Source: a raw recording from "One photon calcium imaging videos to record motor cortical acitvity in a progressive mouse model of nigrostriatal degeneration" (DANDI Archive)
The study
The authors image the primary motor cortex (M1) repeatedly at several ages in freely moving MitoPark mice, which gradually lose nigrostriatal dopamine neurons, and in controls, during a reach-to-grasp task. They ask how cortical activity and skilled movement relate to declining striatal dopamine.

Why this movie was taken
It is one of many recordings in that collection, not chosen for its content: control mouse ncb2746, 20-week age point. Viral CaMKII-GCaMP6f labels excitatory neurons and brightens as calcium rises when a neuron fires; the cells are listed as layer 5 corticospinal. M1 opposite the dominant paw is seen from the side through an implanted prism lens with a head-mounted microscope. Left: fluorescence with out-of-focus glow; any vessels look dark. Right: same field, local dF/F minus its 25 px blur, zeroed at each pixel's 25th percentile, -0.7% (black) to +9.2% (white); field-wide changes are removed, and vessel edges can show with motion or width changes. Recorded at 20 Hz, 7 raw frames averaged per frame (about 0.35 s); 171 frames, 0 to 59.45 s, an excerpt (raw frames 193-1389 of 26793). No motion or bleaching correction was applied here. Reach times and scale are not given; the picture may be rotated or mirrored.

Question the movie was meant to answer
Where and when does local calcium activity change in M1 of this control mouse during the session, if at all?

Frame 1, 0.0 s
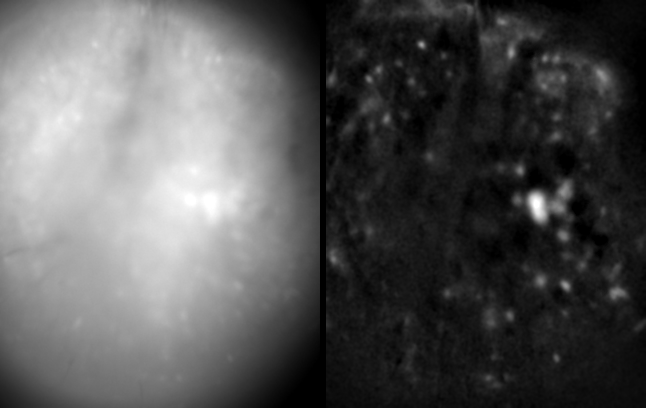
Excitatory neurons of primary motor cortex are being filmed in an awake, freely moving control mouse, seen side-on through a prism. The cells are listed as layer 5 corticospinal neurons, whose axons carry cortical output to the spinal cord. When such a neuron fires, voltage-gated channels admit calcium, GCaMP6f binds it and brightens within a fraction of a second, then fades over roughly a second or less as calcium is pumped out, so bursts outlast the spikes themselves. Nigrostriatal dopamine, which this control should retain, shapes the basal ganglia loops that feed back to M1. The recording asks where and when local firing changes; reach times are unknown, so activity cannot be tied to movement.

At the start, activity is sparse and uneven. One compact group is far above its own low level, led by an elongated source that may be two touching somata or a soma with its proximal dendrite, with several weaker neighbours alongside. Dozens of soma-like points elsewhere are modestly raised, while most tissue is near baseline. The same group is bright in raw fluorescence, so strong expression may contribute there, but its high dF/F suggests elevated calcium. The dark streak in the upper tissue is probably a blood vessel. Whether the group is bursting or tonically active needs later frames.

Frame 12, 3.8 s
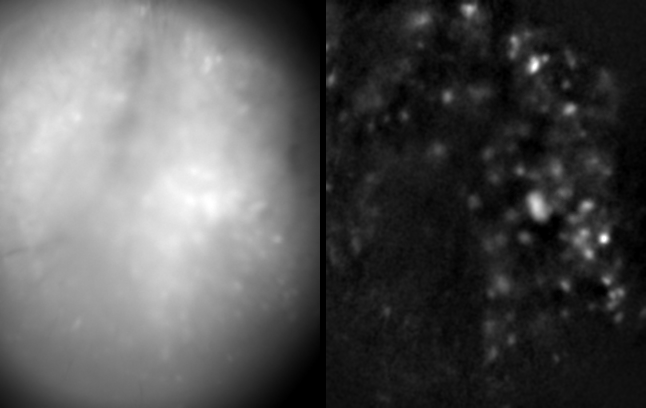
Activity is passing from one dominant group to a larger, scattered population. The group's neighbours strengthen until about 1.4 s and lose more than half their signal by 3.5 s. The elongated source is above the display ceiling until about 2.1 s, so its peak time cannot be read, then falls to a plateau near 7% dF/F from 3.1 to 3.8 s. This answers the earlier question: the neighbours burst and fade, while the elongated source steps down but stays raised. A plateau outlasts the usual GCaMP6f decay after a brief burst, so it probably keeps firing at a lower rate.

Near the upper edge of the tissue, a patch of fine points with a stalk-like extension flares at 0.7 s and fades within about 1.5 s. It could be a dendritic tuft and trunk, or several overlapping processes.

Other neurons join at different times, and by 3.8 s many soma-sized sources are raised on the same side as the dominant group, while much of the opposite side is quiet. The strongest newcomers also appear in raw fluorescence, supporting real calcium rises. Shared input could recruit them, but its source and any link to movement are unknown.

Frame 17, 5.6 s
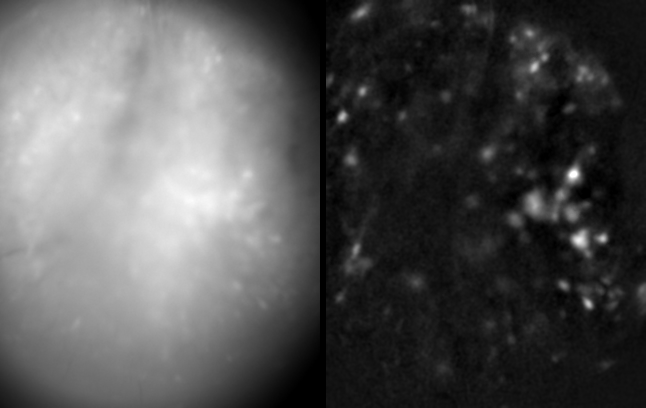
Activity is contracting from the scattered population into fewer, stronger ensembles, so the active set turns over rather than simply growing. Many weaker neurons beside and below the original group fade between 4.2 and 5.2 s. Meanwhile a tight cluster nearby strengthens to about 4.9 s, and its compact neighbour slowly dims.

A new neuron then ignites next to the original group. It is weak at 4.9 s, strong by 5.2 s and still high at 5.6 s, with a process-like extension that may be a dendrite. It also brightens in raw fluorescence, which supports a real calcium rise, probably from a burst of spikes. Cells between it and the elongated source rise together with it, consistent with shared input or local excitation, though scattered light could add to this.

On the formerly quiet opposite side, several separate neurons join from about 4.5 s, so recruitment is no longer confined to one side. Faint streaks near the vessel from 4.9 s could reflect slight tissue motion, but that would not explain these localised rises.

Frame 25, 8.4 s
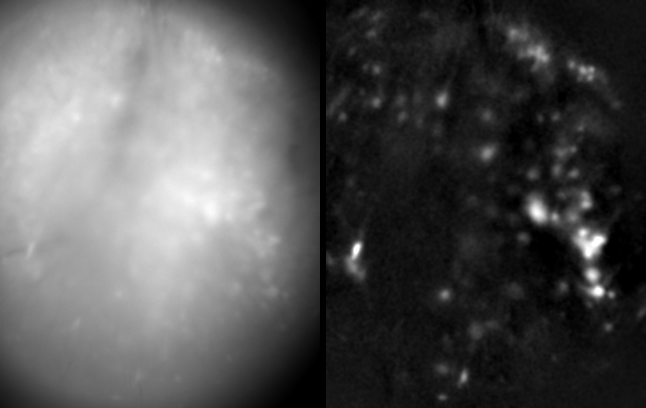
The population goes through a partial lull and then a second, differently weighted recruitment. The neuron that ignited beside the original group declines steadily from 5.6 to 8.0 s. This is slower than GCaMP6f decay after a single burst, so its firing probably tapers rather than stops. The nearby tight cluster also weakens until about 7 s. Between 7.3 and 8.0 s that cluster surges, and a chain of cells leading away from it and the original elongated source follow, all stronger still by 8.4 s. Their near-simultaneous rise suggests shared excitatory input or local recurrent drive.

On the opposite side, one elongated neuron follows its own course: it climbs smoothly through the whole interval, from about 4% dF/F at 5.6 s to the display ceiling by 8.4 s, with a thin process, probably a dendrite. It lies across a fine dark vessel, but it outshines the tissue around it, which a change in the vessel would not do. So slow a climb suggests calcium accumulating during repeated firing, not one burst.

Fine points along the upper edge also strengthen, one patch by 6.6 s and its neighbour by 8.4 s. Late streaks near the vessel suggest slight tissue motion, but the largest rises also appear in raw fluorescence.

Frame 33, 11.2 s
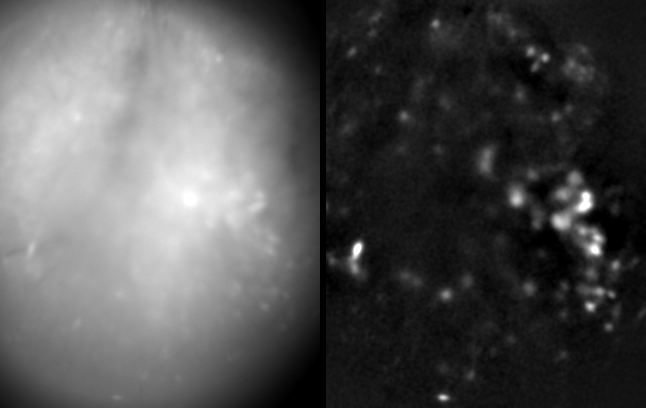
The ensemble is turning over again, with neighbouring neurons exchanging dominance while activity stays concentrated on the same side. The original elongated source fades by about half between 8.4 and 9.8 s. A round neuron beside it then emerges, clear by 10.8 s and strong at 11.2 s. It lies more than two soma widths from the first and was already among the brightest cells in raw fluorescence, so it is a separate, strongly labelled cell now firing rather than the first one shifting.

The tight cluster holds high until about 10.1 s, then weakens unevenly, and the two strong chain cells beyond it fade earlier. Just above the cluster, one cell is raised from 8.7 s and stays high, and adjacent cells join it by 11.2 s. Such staggered timing suggests each cell weighs shared and local input differently, though the circuit source is unknown.

The fine processes along the upper edge peak near 8.7 to 9.4 s, then decline. In contrast, the opposite-side elongated neuron goes on climbing and crests only near 10.8 s in raw fluorescence, after a rise of about six seconds. This strengthens the case for sustained firing.

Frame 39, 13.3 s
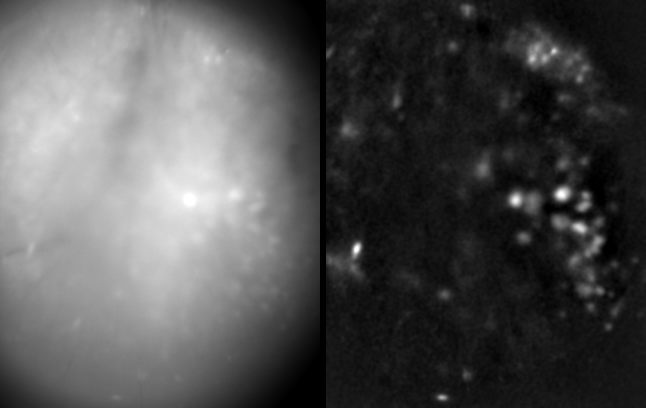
Firing shifts within the main ensemble while the fine processes at the upper edge are recruited again. The touching pair of cells that had joined just above the tight cluster peaks around 11.5 s, then falls steadily over nearly two seconds, probably as firing tapers. A rounded neighbour stays moderate until 12.6 s, then climbs to become one of the strongest cells at 13.3 s, and it also stands out in raw fluorescence. Such opposite courses in adjacent cells argue against shared scattered light or one common drive explaining everything.

The round neuron beside the original source stays active throughout, suggesting repeated spikes, while a dimmer neighbour strengthens from 12.9 s.

At the upper edge, two patches that were mostly weak rise together from 12.9 s and nearly merge by 13.3 s. Overlapping dendrites receiving common input, or dendritic calcium events, could explain this; tissue motion is less likely, since raw fluorescence also rises there. The opposite-side elongated neuron still looks bright because its signal exceeds the display range, but in raw fluorescence it has fallen to about 60% of its crest, so its firing is already tapering. Weaker cells on the deeper-glow side of the ensemble fade.

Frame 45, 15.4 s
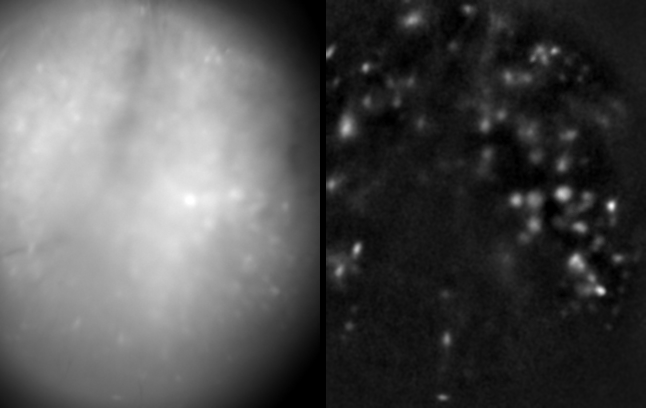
Activity is spreading from a few dominant cells to a broad, distributed population. The fine processes at the upper edge intensify until about 14.0 s, then fade over more than a second, leaving separate points. That course suits a brief shared dendritic calcium event decaying, although overlapping processes cannot be separated.

In the main ensemble, the round neuron and the rounded cell across from it weaken after 14.0 s, probably as firing tapers. A cell in the tight cluster ignites at 13.6 s, peaks near 14.0 to 14.3 s and declines, while a neuron at the ensemble's outer margin climbs from 14.0 s and is strong by 15.0 s.

From 14.3 s, cells between the ensemble and the upper edge join, and by 15.4 s many neurons across the vessel are raised. Their staggered onsets alongside falling neighbours show real recruitment, perhaps through broader shared input. The opposite-side elongated neuron continues its slow fall, down to about a third of its crest by 15.4 s, as a neighbour beside it rises between 14.7 and 15.4 s.

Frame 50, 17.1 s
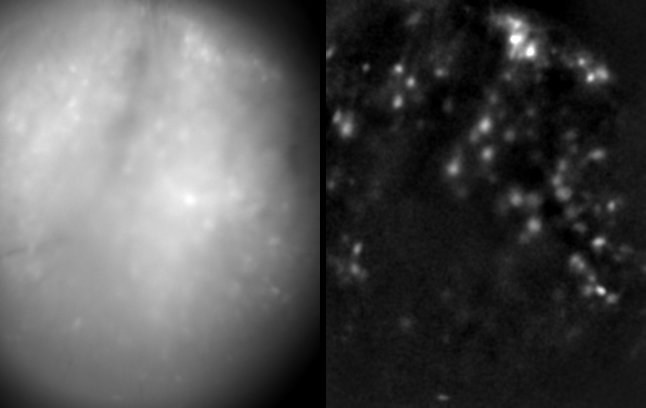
Activity's centre of gravity moves from the main ensemble to the tissue's upper edge. Fine processes there begin to rise beside the vessel at 16.1 s, form an almost continuous band by 16.4 s, then concentrate at its two ends, while the previously active middle dims. The end nearest the vessel is now the strongest local rise in the field and also brightens in raw fluorescence. Its climb over about a second suggests repeated shared input to overlapping dendrites rather than one brief dendritic spike.

Between this edge and the ensemble, a file of neurons beside the vessel strengthens from 16.4 s, and three cells across the vessel rise over the same period. Broad common drive could explain this. Faint streaks suggest slight tissue or focus shift, but many cells hold position while changing in different directions.

In the ensemble, the round neuron and outer-margin cell fade, while a neighbour surges between 16.1 and 16.8 s, so turnover continues. A lone neuron with a thin process, far from the ensemble, falls silent or nearly so.

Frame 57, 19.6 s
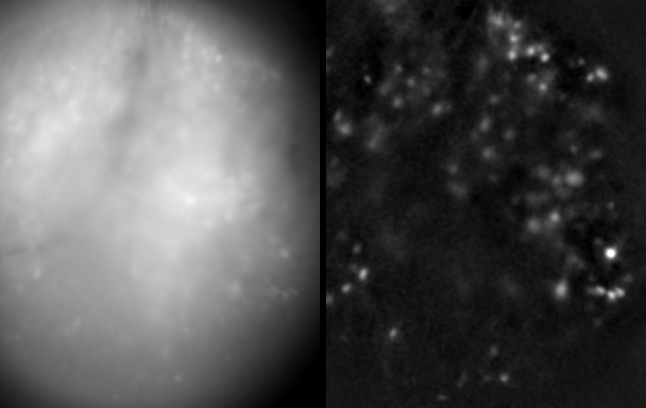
Broad recruitment ebbs while a few individual neurons switch on. The upper-edge processes stay high until about 17.8 s, then fade over roughly a second to separate points, probably as shared input wanes and calcium is cleared. The file of neurons beside the vessel dims from 17.8 s, and the three cells across it are much weaker by 18.9 s. The tissue stays equally sharp, so this joint decline is a real fall in activity.

Within the ensemble, one round neuron peaks near 17.5 s and tapers. A neighbour emerges by 18.9 s, and another nearby source strengthens at 19.6 s. Toward the outer margin, a compact neuron brightens from about 18.2 s to become the strongest local rise at 19.6 s, and also stands out in raw fluorescence. Its climb suggests accumulating calcium from a spike train.

On the opposite side, the elongated neuron fades as its neighbour rises to a peak at 18.5 s. Far from the ensemble a point ignites at 19.6 s; it lies about six soma widths from the lone neuron that had gone quiet, so it is another cell.

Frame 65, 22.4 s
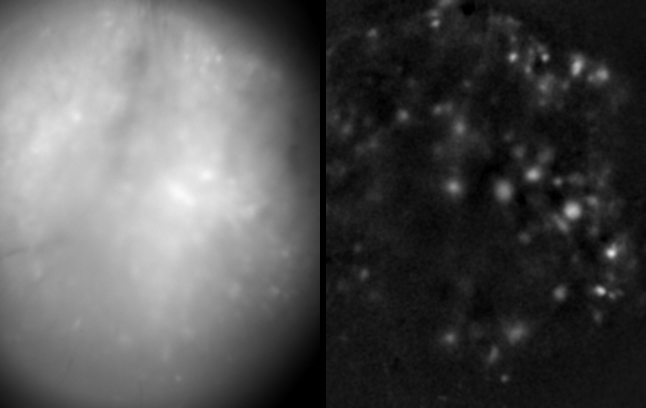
A sparse lull gives way to a new, largely different set of neurons firing almost together. Until about 21.3 s the file beside the vessel and the cells across it mostly keep fading. One cell at the ensemble's edge runs against this, emerging by 20.6 s, peaking near 21.0 s and down to about half by 22.2 s, as a brief burst would. The compact outer-margin neuron crests near 19.9 s and loses only about half its signal over the next three seconds, which supports the earlier idea of a spike train.

Between 21.3 and 22.0 s several round somata in and beside the ensemble ignite, preceded slightly by one nearer the vessel, while the ensemble's previously strongest neuron fades. Two also brighten clearly in raw fluorescence. Two distant, blurrier sources deeper in the field rise weakly over the same second. Shared input could recruit them; neither the position nor the sharpness of the tissue changes during this exchange, so it is a real handover.

At the upper edge, activity moves toward the end away from the vessel, while the opposite-side cells dim.

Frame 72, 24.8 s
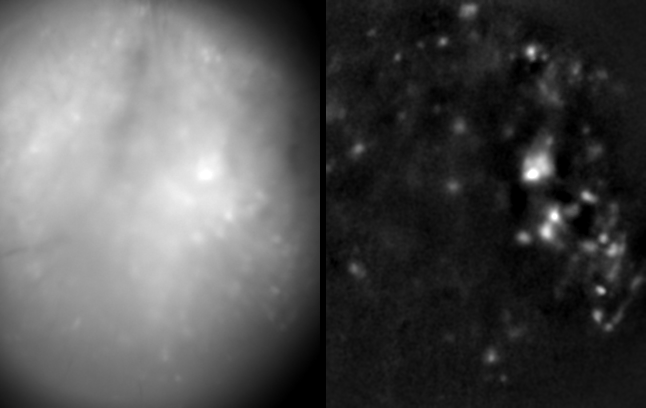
Activity condenses from the scattered set that fired together at 22 s into two strong foci within the main ensemble. One neuron on the vessel side of the ensemble climbs to a first peak at 23.1 s, while a broader, tapering signal beside it, pointing toward the upper edge, rises to a moderate plateau. Between 24.1 and 24.8 s the broader signal doubles and nearly merges with the neuron, forming the brightest spot in raw fluorescence. The two-step climb suggests renewed firing on top of calcium that had not yet cleared. The taper could be a thick proximal dendrite or a second, out-of-focus soma.

Two round somata recruited earlier fade, one by 23.1 s, the other mainly after 24.1 s. Between them, an adjoining cluster is almost silent at 23.8 s and at the top of the display range by 24.8 s, in step with the second rise of the first focus. That joint timing is consistent with shared input or local excitation between the two foci.

At the upper edge, activity concentrates into one point that ignites at 23.1 s, peaks near 23.8 s and is fading by 24.8 s, while its neighbours dim. On the opposite side, one cell rises, then weakens after about 24.1 s.

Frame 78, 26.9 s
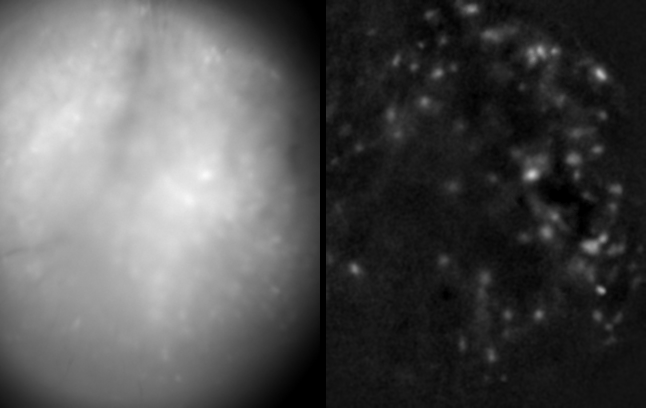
The two concentrated foci are winding down while weaker activity spreads across many other neurons. The vessel-side neuron holds until about 25.5 s and has lost only about a quarter of its signal by 26.9 s, slower than calcium clearance after one brief burst, so its firing probably tapers. The broader signal beside it falls by more than half over the same time, leaving the round soma distinct by 26.9 s; this unequal decay favours a separate out-of-focus cell, though dendrite and soma can clear calcium at different rates. The second focus also fades, its upper cell more than its lower one.

Between the ensemble and upper edge, a diffuse patch becomes a thin band at 25.9 to 26.2 s, then breaks up. It could be an active dendrite, but slight motion along a vessel or fibre could also produce it.

A round neuron beside the first focus emerges by 25.9 s and persists. At the upper edge, the single point gives way to several, and an outer neuron climbs steadily from 25.9 s. By 26.9 s cells across the vessel and deeper in the field join, perhaps through shared input.

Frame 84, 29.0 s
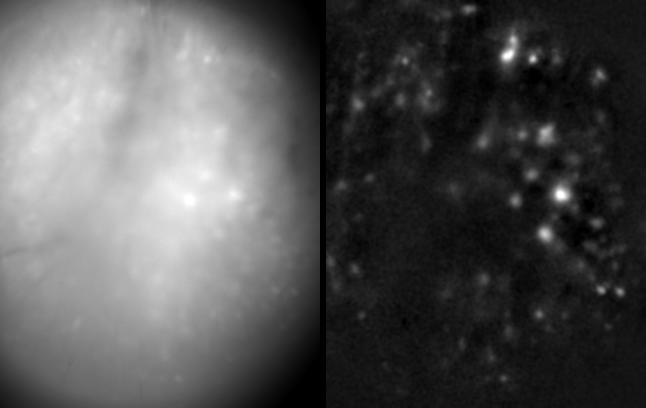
The population passes through a diffuse lull, then a few neurons fire strongly in quick succession. The vessel-side neuron of the first focus keeps dimming and the second focus subsides, so both earlier ensembles are nearly spent. A smooth, tapered patch appears at 27.6 to 28.0 s on the vessel side of the ensemble's round, strongly labelled neuron, and is weaker by 28.3 s. The tissue stays sharp and still meanwhile, and raw fluorescence rises slightly at that spot, so this is probably calcium in a proximal dendrite or an out-of-focus cell.

From about 28.0 s, a source at the upper edge near the vessel ignites, becoming very strong by 29.0 s with a short process. In the ensemble, one round neuron goes from faint to dominant between 28.3 and 29.0 s, probably with a spike burst, while two neighbours strengthen. It occupies the same place as the rounded cell that led at 13.3 s, so the same neuron is probably recruited again. The dominant cell and upper-edge source also brighten in raw fluorescence, while nearby cells stay flat or fade: recruitment is selective.

Between edge and ensemble, a faint band resolves into a soma-like point with a process toward the upper edge, possibly an apical dendrite.

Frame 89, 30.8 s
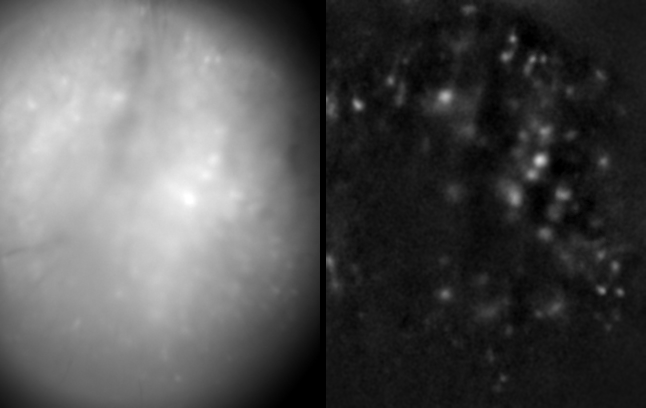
Firing passes from the two sources that had just ignited to neighbouring cells and to a neuron across the vessel. The dominant round neuron holds until about 29.7 s, then falls over the next second, while its neighbour on the deeper side fades more gradually. The upper-edge source dims from 29.4 s, leaving separate points. These declines fit bursts ending or tapering as calcium is cleared.

Meanwhile a neuron between the round cell and the upper edge emerges at 29.7 s and climbs to become the ensemble's strongest by 30.4 s. Beside the vessel, on its other side, a diffuse patch sharpens into a bright soma-like source between 29.7 and 30.8 s. Both also brighten in raw fluorescence, supporting real calcium rises. Farther out, a compact cell peaks near 29.7 to 30.1 s.

At 30.8 s the ensemble's vessel-side neuron abruptly broadens. The added signal is the same tapered flank that glowed at 27.6 to 28.0 s, and the tissue has not measurably shifted from the frame before, so a proximal dendrite or an adjoining out-of-focus cell is probably active again.

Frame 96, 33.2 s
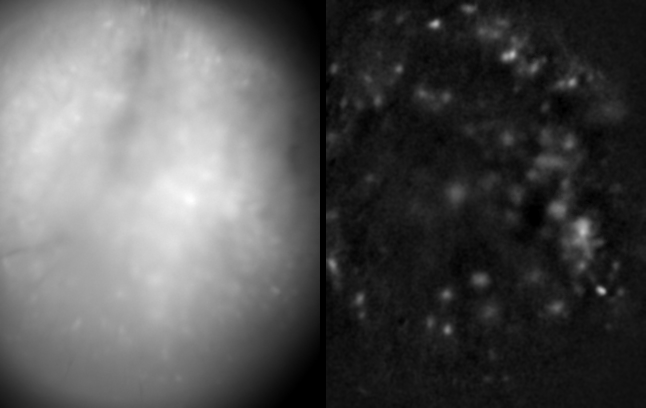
Activity moves from the ensemble's centre to its outer margin, where a branched patch and then a compact soma lead. The patch is faint at 31.1 s, rises sharply by 31.5 s and stays moderately raised. From 32.5 s a compact soma on its flank climbs from about 1% to 5% dF/F, so by 33.2 s the strongest signal lies there. The patch's short, radiating outline could be dendrites or several overlapping cells; the soma's separate, later rise favours more than one element. The soma stands out in raw fluorescence as it climbs, whereas the patch barely does.

The ensemble's former strongest neuron and its touching neighbour fade over about two seconds, probably as firing tapers, while the lower cell of a nearby pair strengthens until about 32.2 s and then holds or dims slightly. The tapered flank on the ensemble's vessel-side cell is clearest at 31.1 s and mostly gone by 32.2 s. A small sideways shift at 31.1 s may sharpen it, but cannot be its only cause, since it was already present before that shift.

Deeper in the field, two neurons rise together to a peak at 31.8 s and fade to about half by 33.2 s. Across the vessel, the bright source dims into weaker points, while upper-edge processes strengthen from 32.2 s.

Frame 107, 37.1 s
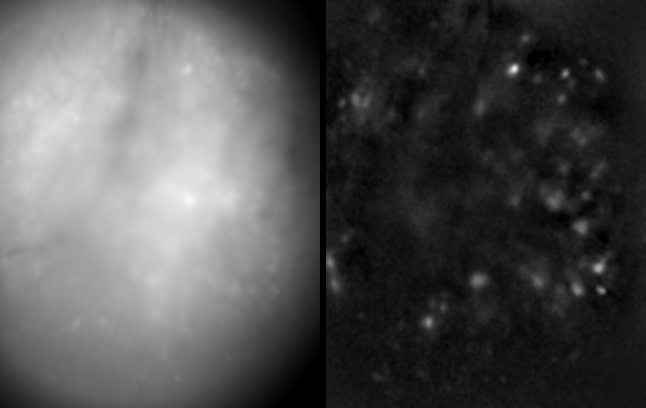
Activity condenses from the broad set at 33 s into brief relays among neighbouring cells, with one strong source at the upper edge. The branched patch at the outer margin loses its radiating part by 34.6 s, leaving a compact soma that is strongest near 33.9 to 35.0 s and then dims slowly through 37.1 s. This unequal decay favours overlapping cells or processes over one uniformly active neuron, while the soma's persistence suggests repeated spikes. Toward the vessel, a pair of sources emerges at 34.6 s, peaks near 35.0 s and fades. A crescent-shaped group between it and the soma builds from 35.0 s to about 36.0 s, then weakens. This sequence could reflect staggered input, but does not prove one group drives the next.

At the upper edge, the row of points thins as an adjacent source sharpens and becomes dominant by 36.4 s. Its smooth two-second climb to about 9% dF/F, also plain in raw fluorescence, is several times larger than the tissue's small sideways shift at this time could produce, so it is a real calcium rise. Most cells across the vessel quiet. A deeper round neuron fades, then reappears by 37.1 s, when another outer-margin cell joins.

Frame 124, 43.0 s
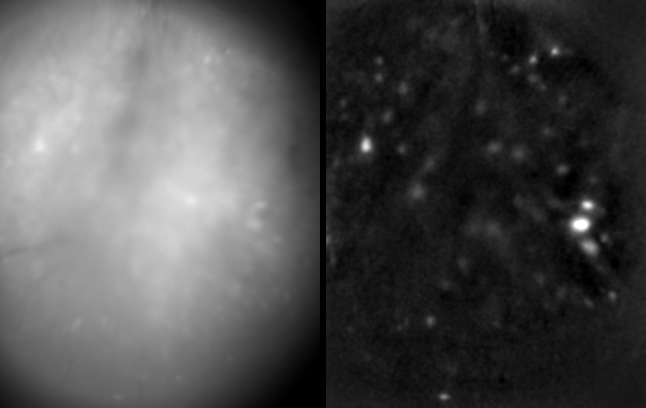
Activity spreads across both sides of the vessel, then condenses into one intense group at the ensemble's outer margin. By 38.1 s two cells across the vessel are raised, and by 39.2 s at least four are. The strongest has a thin process slanting toward the upper edge, probably an apical dendrite. Two ensemble neurons strengthen over the same period. Shared input could explain this joint recruitment.

The decline is staggered: the crescent-shaped group fades after 38.1 s, one ensemble neuron peaks near 39.9 s, and most cells across the vessel weaken over two to three seconds, probably as firing tapers. The single upper-edge source gives way to a row of points that thins.

At the outer margin, two adjoining sources are strong by 42.0 s. By 43.0 s one dominates, flanked by two neighbours, and all stand out in raw fluorescence. The dominant cell sits where the compact soma led at 33 to 35 s, so the same neuron probably fires again, this time more strongly. This suggests burst firing with shared or local excitation. A distant cell across the vessel also brightens strongly, so recruitment is not purely local. Vessel-edge streaks indicate slight motion, but not enough to explain these rises.

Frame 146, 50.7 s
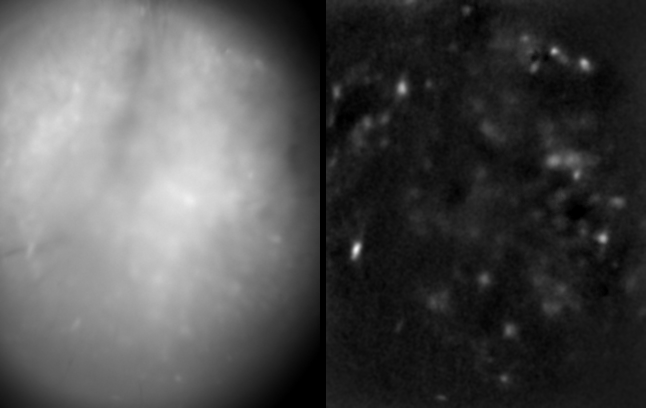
The intense outer-margin group winds down and activity disperses. Its dominant neuron crests near 43.4 s and weakens progressively until 46.9 s, far slower than GCaMP6f clearance after one brief burst, so its firing probably tapers. Several neighbours form a new cluster by 48 s, then fade. By 50.7 s the former core is dark, while a band of cells toward the upper edge is raised, so the active set has moved within the ensemble.

Beside the vessel, two nearby somata alternate: the lower fades as the upper peaks near 45.1 s, with a long process toward the upper edge, then the lower is stronger again by about 48 s. The process is probably an apical dendrite, though vessel-edge motion could add to it.

Across the vessel, the strong cell gives way to a chain of neighbours by 46.9 s, and another neuron leads at 50.7 s. Farther away, the elongated neuron that was active from about 5 to 17 s returns at the same place after some thirty quiet seconds. It builds from about 47 s to become the strongest local rise, also in raw fluorescence, again with a ramp of several seconds that suggests repeated firing. Upper-edge points strengthen by 48.3 s, then shift away from the vessel. Diffuse patches from 46.9 s may be out-of-focus cells.

